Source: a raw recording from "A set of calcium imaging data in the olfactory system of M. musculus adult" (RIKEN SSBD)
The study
Two-photon GCaMP imaging in living mice of sensory neurons, their axon terminals in olfactory bulb glomeruli, and mitral/tufted cells, comparing activity during nasal airflow and during odors at several dilutions.

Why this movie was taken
It is one odor recording of many, not chosen for its content. Tracheotomized mouse, GCaMP3 in mitral/tufted cells (dendrites in glomeruli, inferred), artificial sniffing at one cycle per 0.6 s (inferred), amyl acetate 1:100 (dilution from file name). Stimulus times are not recorded; onset at about 55 s is inferred from signal timing in sampled trials of the series; the end is unknown. Both panels show the same 509 x 509 µm field. Left: fluorescence in gray. Right: dF/F against the mean of 48-53 s: black no change, red +30%, yellow +80%, white +150% or more, blue -25%, cyan -50%. 88 frames, 0.429 s apart, 39.9 to 77.3 s of an 81 s recording. The 3-frame running mean blurs timing; there is no motion or bleaching correction. Single sniffs are not resolved, and flicker or banding may be aliasing.

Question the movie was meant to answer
Does fluorescence across the field change around the inferred odor period, and if so where, in which direction and for how long?

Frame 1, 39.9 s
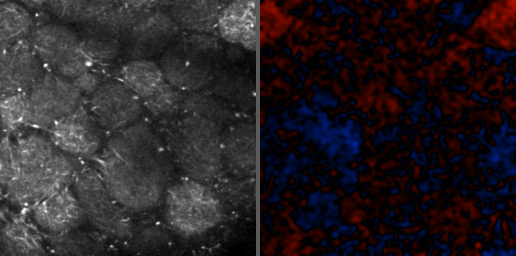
The mitral and tufted cells are at rest in the olfactory bulb's glomerular layer, with weak, uneven calcium fluctuations about 15 s before the inferred odor. GCaMP3 fills their dendrites, which branch into the fine mesh of rounded glomeruli, mostly about 60-130 µm across. The brighter strands and puncta between glomeruli are probably dendrites passing through. The dark borders probably hold unlabelled periglomerular cells and vessels.

From other work, sensory neurons expressing the same odorant receptor converge on one or two glomeruli per side of the bulb and release glutamate onto these tufts, while local interneurons inhibit them. Airflow alone drives sensory axons in about half of glomeruli and mitral cell dendrites in about 80% (reviewed in PMC13116878). Amyl acetate should therefore excite some glomeruli and perhaps suppress others, on top of activity paced by artificial sniffing.

Most of the field lies close to its 48-53 s reference. Glomeruli at two corners of the field are about 10% above it, while a bright one near the centre-left and one at the far edge sit about 5-7% below. Because these patches are about glomerulus-sized, they probably reflect shared input to sister cells, although slow drift or aliased sniffing could contribute. Resting brightness also differs between glomeruli, but that partly reflects GCaMP expression and cannot be read as activity.

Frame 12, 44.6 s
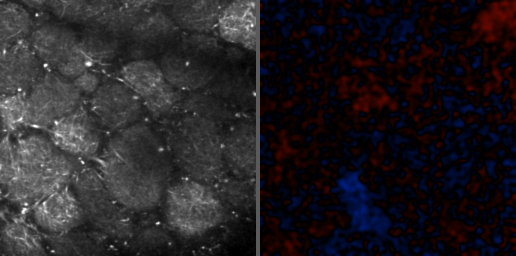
The mitral and tufted cells keep fluctuating glomerulus by glomerulus, with no field-wide response, as expected about 10 s before the inferred odor. The centre-left glomerulus that was below reference rose about 6% above it within a second, then wavered and is near reference now. That quick reversal argues against slow drift there, leaving changing shared input or aliased sniffing. The far-corner glomerulus stays modestly raised, wavering between about 3% and 8%, while the other raised corner has returned to reference.

The most consistent change is in the dim tufts beside the large oval glomerulus. They fell slightly below reference by 41.6 s, partly recovered at 42.5 s, and are again low, but by only about 6%. Sister dendrites there may be receiving less sensory drive or more periglomerular inhibition. Equally, they may simply be more active during the 48-53 s reference, and the dip is only about twice the usual baseline scatter, so this is not proof of suppression.

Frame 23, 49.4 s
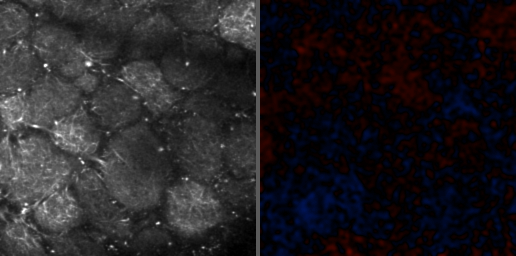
The mitral and tufted cells still show only small, local calcium fluctuations, with no sustained response about 6 s before the inferred odor. Tufts in the large glomerulus at lower left and its small bright neighbour rose modestly together at 45.5 s, lost most of that within a second, and dipped below reference by 47.6 s. The small glomerulus is mildly low again now. Such shared, reversible swings probably reflect common input from airflow or local circuits. Sniffing once per 0.6 s, sampled every 0.429 s, would also alias to a false rhythm of about 1.5 s, close to the waxing and waning of the far-corner glomerulus.

The dim tufts beside the oval glomerulus had returned near reference by 45.5 s and have since wavered around it, so their earlier dip, which I called the most consistent change, was not lasting suppression. The current frame lies inside the 48-53 s reference, so its small deviations measure spontaneous variability against which any odor response must stand out.

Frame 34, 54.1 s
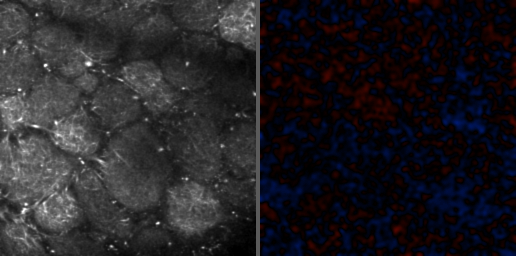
The mitral and tufted cells remain in baseline fluctuation, with no sustained or field-wide response about 1 s before the inferred odor. Most glomeruli carry a shared rhythm of about 1.5 s and a few percent, whose phase shifts steadily with the order in which they are scanned. A single sniff every 0.6 s would look like this at this sampling, so much of the wandering probably reports common, sniff-paced airflow drive. Neighbours can therefore seem opposed for a moment: at 50.2 s the large lower-left glomerulus was slightly raised while its small bright neighbour was low, yet over the baseline the two tend to rise and fall together. The oval glomerulus and the dim tufts beside it follow the rhythm least, so their airflow input is probably weak.

The most persistent dip, in a sliver of tissue at the edge beside the large glomerulus, lasted from 51.9 to at least 53.2 s and had gone by 54.1 s; the field as a whole shifted too little for tissue motion to be a likely cause. The dim tufts are back at reference. None of this stands out from spontaneous variability.

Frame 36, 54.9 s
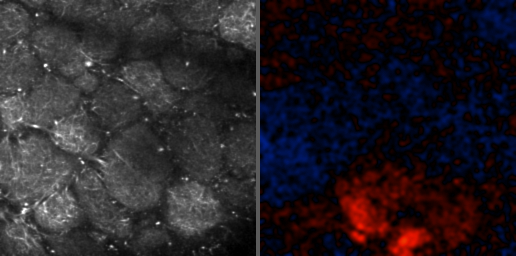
Mitral and tufted cells of selected glomeruli have begun what is probably the amyl acetate response, close to the inferred onset. By 54.9 s two dim glomeruli stand about 15-20% above reference, nearly 30% at their brightest: one wedged between the large oval glomerulus and the small bright one at lower left, the other at the field's lower edge. This is well beyond the earlier wandering, although the running mean dilutes a new response and can spread it backward in time. Their sensory axons probably carry receptors sensitive to amyl acetate, driving glutamate release and calcium entry into sister tufts.

The lower half of the oval glomerulus and the bright one beyond it rise by only about 5-8%, while the oval's upper half stays at reference. Because that boundary cuts through one glomerulus, odor arrival or a sniff partway through the scan may explain it. The upper field was probably scanned too early to show a response, so only the lead over neighbours in the same scan rows, such as the small bright glomerulus, points to faster recruitment.

The large lower-left glomerulus and centre-left tissue are slightly low, possibly from lateral inhibition, but such small dips occurred at baseline.

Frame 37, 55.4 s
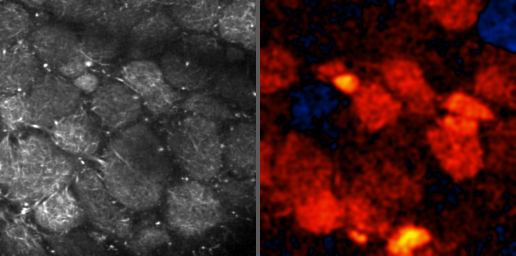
Mitral and tufted cells across the field have now joined the probable amyl acetate response, each glomerulus by a different amount. Within 0.43 s the lower-edge glomerulus rose from about 20% to 50% above reference, more in its core, and a small round one near the centre-left group to about 50-60%. Several others gained about 20-35%, including two adjoining glomeruli on the far side. Sharp steps at glomerular borders fit separate receptor inputs with different sensitivities to this strong odor.

The wedged glomerulus, one of the first to rise, gained little more and stands near 17%, so its response has levelled off, perhaps through feedback inhibition or limited drive.

A bright corner glomerulus is about 7% below reference across its whole extent, and one centre-left glomerulus is weakly low. Periglomerular or short-axon cell inhibition, or reduced airflow drive, could cause this, but the dips are still small and persistence must be tested.

The large lower-left glomerulus is now raised, so its earlier dip was not lasting inhibition. The earlier confinement to lower glomeruli probably reflected odor or sniff arrival mid-scan.

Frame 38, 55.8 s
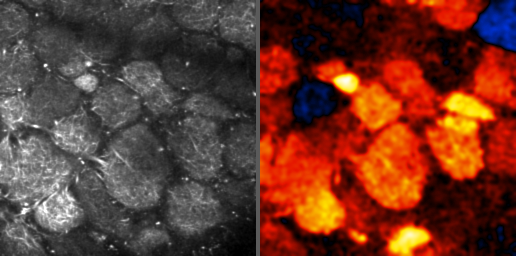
Mitral and tufted cells are now strongly driven in much of the field, and the large oval glomerulus has joined late. Its tufts rose from about 8% to 40% above reference in 0.43 s, throughout its outline, so many sister dendrites were probably recruited together. A less sensitive receptor or the next sniff could explain the delay.

Earlier responders also climbed: the small round glomerulus passed 100%, the upper of the far-side pair reached about 75%, and the bright lower-left one about 60%. Calcium may be building over successive sniffs, though the running mean spreads out the rise.

The bright round glomerulus below the far-side pair stays near reference, which supports receptor selectivity over a field-wide brightness change. The wedged glomerulus, among the first to rise, holds at a modest 17%.

The corner glomerulus has doubled its deficit to about -15%, and the centre-left one stays about 5% low, now sharply bounded beside strongly active neighbours. Lateral inhibition or loss of airflow-driven input could produce this, but consecutive averaged frames are not independent.

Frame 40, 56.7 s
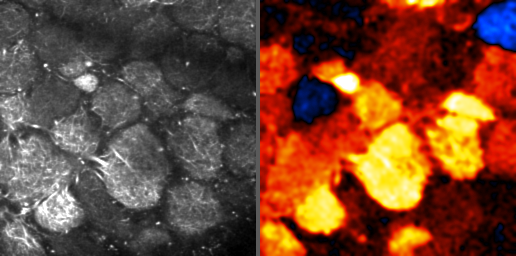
The mitral and tufted cell response is separating into glomeruli that keep building and others that fade while the probable odor continues. The oval glomerulus climbed steeply to about 90% above reference, and the strands fanning into its side rose with it, probably the parent dendrites of its tufts. Because it now exceeds some earlier responders, low receptor sensitivity alone no longer explains its delay well. The far-side pair also grew, and the lower-left corner glomerulus joined later, from about 20% to 60%.

Meanwhile the lower-edge glomerulus fell from about 85% to 60%, the elongated one above the oval from about 35% to 17%, and the one beside the far-corner glomerulus from about 35% to 17%. The wedged one dipped to about 9% but remains above reference. Receptor adaptation or growing inhibition could cut these short, with sniff aliasing an alternative.

The far-corner glomerulus sank further, to about -25%, and the centre-left one stayed slightly low. This average shares no frames with the one at 55.4 s, so the suppression is genuinely sustained. In other mice, calcium suppression in these dendrites was nearly always matched by reduced glutamate input (PMC8059884), so lost airflow drive is at least as likely as lateral inhibition.

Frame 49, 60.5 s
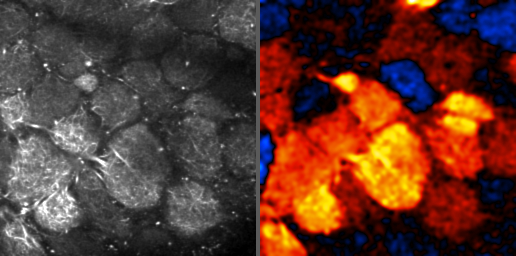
The mitral and tufted cells have passed their peak, and the pattern is sharpening into persistent responders, faded glomeruli and suppressed ones. The oval glomerulus has eased only from about 90% to 60% above reference over nearly 4 s, too slowly to be mere GCaMP3 decay, so its input probably continues while receptor neurons adapt or presynaptic inhibition grows. The lower-edge glomerulus lost nearly its whole response by about 58.8 s. Such a brief burst in one of the first responders would fit a sensitive receptor whose neurons adapt quickly to strong odor.

The elongated glomerulus above the oval reversed sign: excited earlier, it crossed below reference by 58.0 s and has deepened to about -12% within its borders. Delayed lateral inhibition, or lost airflow drive after adaptation, could explain this. A glomerulus beside the far-corner one and tissue at the near edge made the same switch, to about -10% and -20%. The far-corner glomerulus itself has eased from about -25% to -13%, and the centre-left one is close to reference.

The far-side "pair" is probably three units: the lower one's bulk fell to about 33% while a sharply bounded strip atop it stayed near 70%.

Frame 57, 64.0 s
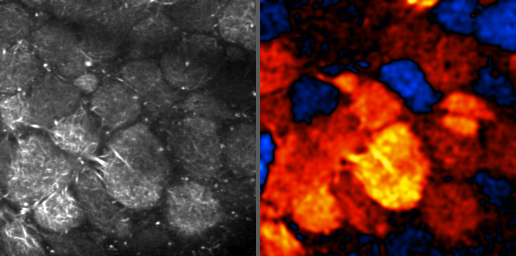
The mitral and tufted cells are in a slow, glomerulus-specific decline, with the oval glomerulus holding while most other strong responders weaken. The oval's tufts stay near 60% above reference, wavering from frame to frame without a clear trend, and the thick strand inside them, probably a parent dendrite, remains higher. Its sensory input therefore probably continues, whereas the small round glomerulus and the bright lower-left one fell to about 40-45%, perhaps through receptor adaptation or presynaptic inhibition.

On the far side, the upper unit began fading first, the strip beneath it stayed high until about 61.8 s and then followed, and the lower bulk sank to about 15-20%. These different time courses support three separate units.

The elongated and far-corner glomeruli remain suppressed at about -15%, the one beside the far corner at about -12%, and the centre-left one is slightly low again, by about 7%. Such lasting lows beside active neighbours fit continuing lateral inhibition or reduced airflow drive, which these frames cannot separate.

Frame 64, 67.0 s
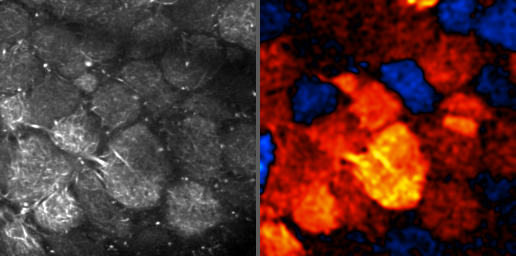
The mitral and tufted cells continue their slow, uneven decline, with no synchronous collapse that would mark the odor's end. The oval glomerulus eased only slightly, to roughly 55% above reference, and its inner strand stays higher, so its sensory drive probably persists about 12 s after onset.

Weaker responders lost proportionally more. The large lower-left glomerulus sank from about 22% to 15%, most in its upper interior, so it now stands apart from the bright glomerulus above it, which held near 30%. Receptor adaptation or presynaptic inhibition could wear down weakly driven inputs sooner, but these frames cannot separate them. Two others do not follow the decline: the wedged glomerulus, at about 9% around 56.7 s, has recently wavered near 20%, and the large round far-side one has crept up to 19%. Adaptation is therefore not uniform.

The elongated and centre-left glomeruli and the one beside the far corner stay suppressed within unchanged borders, while the far-corner glomerulus is slightly shallower, near -11%. Most lows have not relaxed as excitation weakens, so the inhibition, or loss of airflow drive, need not scale with neighbouring activity.

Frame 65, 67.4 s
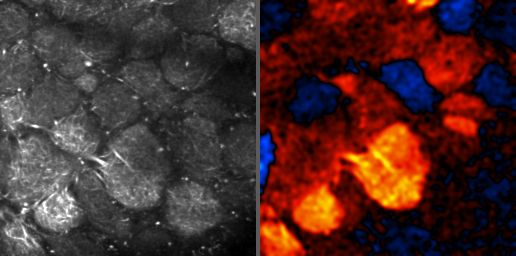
Mitral and tufted cells in different glomeruli change in opposite directions here, breaking the slow decline. The glomerulus between the oval and elongated ones loses about half its response, from roughly 33% to 15% above reference, the wedged one falls from about 17% to 7%, and one at the far edge drops to reference. Meanwhile, the bright lower-left glomerulus climbs from about 40% to 50%, and tissue toward the upper edge, almost silent during the odor until now, rises from about 5% to 11%.

The lower-left glomerulus rises while the bright round one across from it, scanned at the same moment, sinks toward reference, so scan timing alone cannot explain the split. Because frames are averaged in threes, the underlying swings are probably larger. Falling odor drive is possible, and sniff-locked drive sampled unevenly could also contribute; later frames are needed.

The oval glomerulus eases only slightly, to about 50%, with its strands still highest, so its drive probably continues. The far-corner glomerulus is abruptly released from about -11% to -3%, whereas the one beside it and the elongated and centre-left ones stay suppressed.

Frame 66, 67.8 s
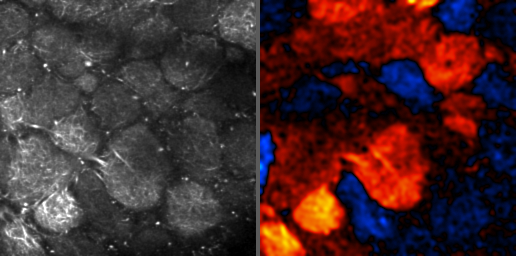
Mitral and tufted cells of the oval glomerulus are losing their excitation abruptly, possibly because the odor is ending. Their tufts fall together from about 50% to 28% above reference in 0.43 s, the steepest drop since the response began, and the running mean probably softens it. Their parent strands fall almost as far and barely stand out.

The wedged glomerulus, among the first to respond, swings from about +7% to -9% within a sharp border. Losing odor drive could expose adapted sensory axons or lingering inhibition there. The bright round glomerulus opposite also dips slightly below reference, and the one between oval and elongated fades to about 4%.

The bright lower-left glomerulus, however, holds near 50%, the large far-side one strengthens to about 27%, and tissue toward the upper edge rises further, to about 20%, which argues against a brightness or focus shift. Inputs may turn off at different speeds, but the upper-edge rise, in tissue that hardly responded to the odor, looks more like a response to falling odor. The earlier fading at 67.4 s may therefore have been the start of odor offset; persistence will decide. The far-corner and centre-left glomeruli are near reference, while the one beside the far corner stays at about -12%.

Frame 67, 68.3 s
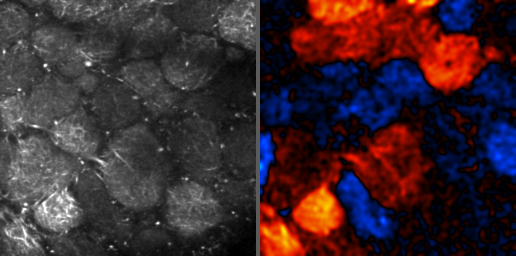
Mitral and tufted cells in many glomeruli are now losing excitation together, which makes odor offset the likelier reading, though the consecutive averages overlap. The oval glomerulus halves again, from about 28% to 14% above reference, its inner strand only slightly higher. Such a fall over successive frames fits withdrawn sensory drive plus GCaMP3 decay better than slow adaptation.

The far-side strip drops from about 30% to near reference, and the small round glomerulus loses its remaining response. The glomerulus between the oval and elongated ones crosses to about -10%, and one at the far edge sinks to about -16%. Lingering inhibition or adapted airflow responses could produce these undershoots; the wedged glomerulus also deepens to about -13%.

The bright lower-left glomerulus still holds near 50%; tightly bound odor or slow clearance might sustain it. Along the upper edge the rise continues, from about 20% to 27%. Those glomeruli stayed within about 5% of reference during the odor, so this is new excitation, probably an offset response, not a lingering one. Some mitral and tufted cells in other mice respond to falling odor concentration (PMC6397952). Release from inhibition or from over-driven, silenced sensory axons could cause it. The bright lower-left glomerulus shares scan rows with the falling oval, so scan timing alone cannot explain their difference.

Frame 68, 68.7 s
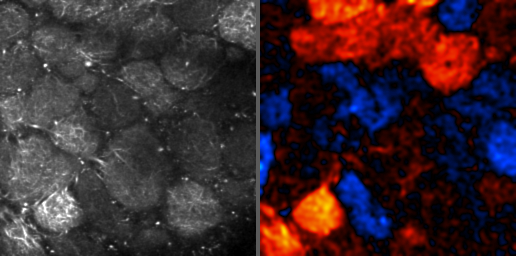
Mitral and tufted cells of the oval glomerulus have now lost nearly all of their odor response, falling from about 14% to 4% above reference, with only faint strands still raised. This average shares no frames with the one at 67.4 s, when the oval stood near 50%, so the collapse is sustained and fits odor offset. The large lower-left glomerulus also returns near reference.

Some suppressed units relax in parallel: the elongated glomerulus recovers most of its deficit, the centre-left area moves slightly above reference, and the far-corner glomerulus rises to about 6% above it. Inhibition tied to the odor is probably lifting, or airflow drive returning. The one beside the far corner stays at about -11%, and the wedged, far-edge and between-oval-and-elongated glomeruli lie near -12 to -18%, so inhibition or adaptation lingers there.

The bright lower-left glomerulus holds near 50%, which fits slower clearance of its drive. The lower-edge glomerulus, silent since about 58.8 s, rises again to about 11%. The upper-edge glomeruli are at about 29%, newly excited since 67.4 s, although the large round far-side one eases slightly. Odor offset is therefore switching some glomeruli on as it switches others off.

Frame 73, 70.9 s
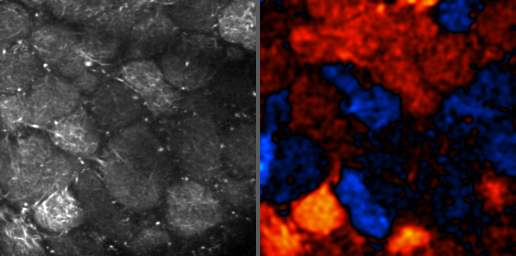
Mitral and tufted cells are now past the probable odor offset, and some early responders are excited again. The oval glomerulus stays near reference for these 2 s, confirming a lasting loss of drive. The lower-edge glomerulus, which responded first and faded by 58.8 s, climbs from about 11% to 37% above reference. The elongated one, also excited early and then suppressed, passes from near reference to about 17% high, its tip near the large round far-side glomerulus slightly ahead. Falling odor may release their sensory inputs from adaptation, or their tufts from inhibition, while residual odor or airflow excites them. Rebound firing is another possibility.

The far-corner and centre-left glomeruli, low during the odor, likewise stand about 8-9% above reference. The one beside the far corner and the near-edge tissue stay at about -10% and -25%, so suppression does not always rebound. The wedged glomerulus, another first responder, stays near -14%.

The large round far-side glomerulus halves, from about 27% to 13%, and the upper-edge area eases from about 29% to 21%, so offset excitation can be brief, but the bright lower-left one holds near 46%. The far-edge glomerulus partly recovers, whereas the large lower-left one dips slightly below reference.

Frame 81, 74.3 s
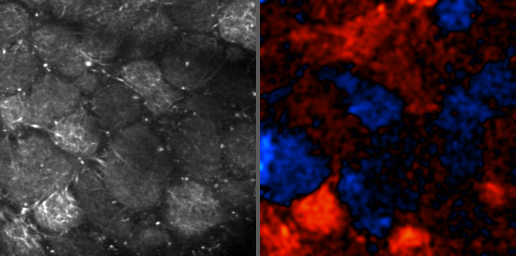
Mitral and tufted cells are giving up their late excitation gradually, while suppression is shifting between glomeruli. The bright lower-left glomerulus, which had held near 50% above reference, eases from about 46% to 29%, the lower-edge one passes a peak near 42% at 72.1 s and falls to 27%, and the broad raised area toward the upper edge weakens from about 21% to 14%. A smooth decline over 3 s, unlike the oval's collapse, fits slowly fading drive. The lower-edge glomerulus's rebound was therefore transient.

The large lower-left glomerulus instead deepens from slightly low to about -12% across its full outline, mostly between 71.3 and 72.1 s, and stays there. Excited during the odor, it now probably has adapted sensory axons that respond less to airflow, or delayed periglomerular inhibition. Its neighbour weakens as it deepens, so lateral inhibition from that neighbour alone explains it poorly.

The wedged glomerulus is finally relaxing, from about -14% to -7%, and the far-edge one returns slightly above reference. The glomerulus beside the far corner and the one between oval and elongated remain low, near -11% and -8%, whereas the far-corner, centre-left and elongated glomeruli keep slight elevations, so recovery is local.

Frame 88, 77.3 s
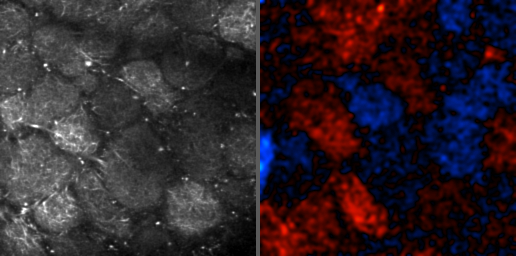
Mitral and tufted cells are still reorganizing as the movie ends. The wedged glomerulus, suppressed since about 67.8 s, climbs from about -7% to near reference by 76.0 s and to about 15% above it at 77.3 s. Sensory axons recovering from adaptation, or fading inhibition, could let airflow drive its tufts again.

Its bright lower-left neighbour drops from about 29% to 8%, in two steps, and the lower-edge glomerulus returns to reference, so this late excitation is ending. The large lower-left glomerulus loses about half its deficit, except at the field margin, which stays near -25%, while the bright one above it rises to about 15%. Release from inhibition by the fading neighbour is possible, but the last jumps coincide and could reflect sniff phase; no later frame tests them.

The far-side glomerulus above the bright round one, probably the former responder's lower bulk, slips to about -8%, and the glomerulus beside the far corner is still about -9%. The elongated one and the upper-edge area stay about 7-12% high. The field has therefore not fully returned to baseline some 9 s after the probable offset.

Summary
Mitral and tufted cells gather receptor-specific sensory input in glomeruli, where local interneurons can shape it. From 39.9 to 54.5 s, their GCaMP3 signal wandered by only a few percent, much of it probably a shared sniff rhythm aliased to about 1.5 s. Two dim glomeruli rose at 54.9 s, in the part of the field scanned late, and by 55.4 s excitation was widespread but unequal. The oval glomerulus joined at 55.8 s and reached about 90% above reference by 56.7 s.

Some early responders then faded, and the elongated glomerulus switched from excitation to suppression by 58.0 s. The oval glomerulus stayed near 50-65% from about 60 to 67.4 s. The far-corner glomerulus fell to about -25% and eased to -11%; the centre-left one was only slightly low. Receptor selectivity, adaptation, and inhibition or lost airflow drive probably combined to produce these courses.

The oval glomerulus collapsed between 67.4 and 68.7 s, the probable odor offset. At the same time, glomeruli toward the upper edge, nearly silent during the odor, switched on. Others held their excitation, became excited again or turned low, and these after-effects were still changing at 77.3 s. Two repeat recordings of this field show nearly the same course in each glomerulus, so the pattern is reproducible.

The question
Yes: fluorescence changes sharply around the inferred odor period, in patches bounded by glomeruli. Increases appear at 54.9 s in the lower field, spread by 55.4 s and mostly peak around 56-57 s. The 64.0 s frame shows both signs, with the oval glomerulus near 60% above reference, the elongated and far-corner ones about 15% below and the centre-left one about 7% below. Excitation lasts from about 3 s at the lower edge to about 13 s in the oval glomerulus, and over 20 s in the bright lower-left one. The 68.3 s frame catches the probable offset, with excitation lost in the oval and gained toward the upper edge.

Location and direction are clear, but timing and cause only partly so: odor timing is inferred, averaging and scan order blur onset, sniffs alias, and there is no air-only control.

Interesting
1. Glomeruli toward the upper edge stayed within about 5% of reference during the odor, then rose to nearly 30% at its probable end, while the lower-edge one fired early, fell silent and rose again. Mouse bulb glomeruli with inverted odor-off responses are known (PMC13066794). Release from inhibition, or recovery of over-driven sensory axons as odor clears, could explain both. I am confident of the sequence, which repeats, less of its cause. Imaging sensory axons and tufts together, over several dilutions and with GABA receptors blocked, could separate them.

2. Around 68 s the oval glomerulus collapsed while the bright lower-left one held near 50%, easing only after 70.9 s, and the wedged one swung from about +20% to -14%, then recovered to about +15% by 77.3 s. Drive may clear at different speeds, with inhibition or adaptation lingering. The divergence is clear and repeats. Recorded valve and odor traces, varied odor durations and longer recordings would test this.

3. The far-corner glomerulus was low from about 55.4 to 67.0 s, then rose about 10% above reference, whereas the one beside it stayed near -11% to the end. This could be lateral inhibition or lost airflow-driven activity. In other mice, suppression in mitral and tufted dendrites usually matched reduced glutamate input, with little evidence for lateral inhibition (PMC8059884). I am fairly sure of the decrease, not its mechanism. Comparing odor responses with airflow on and off, while imaging its sensory axons, would help.

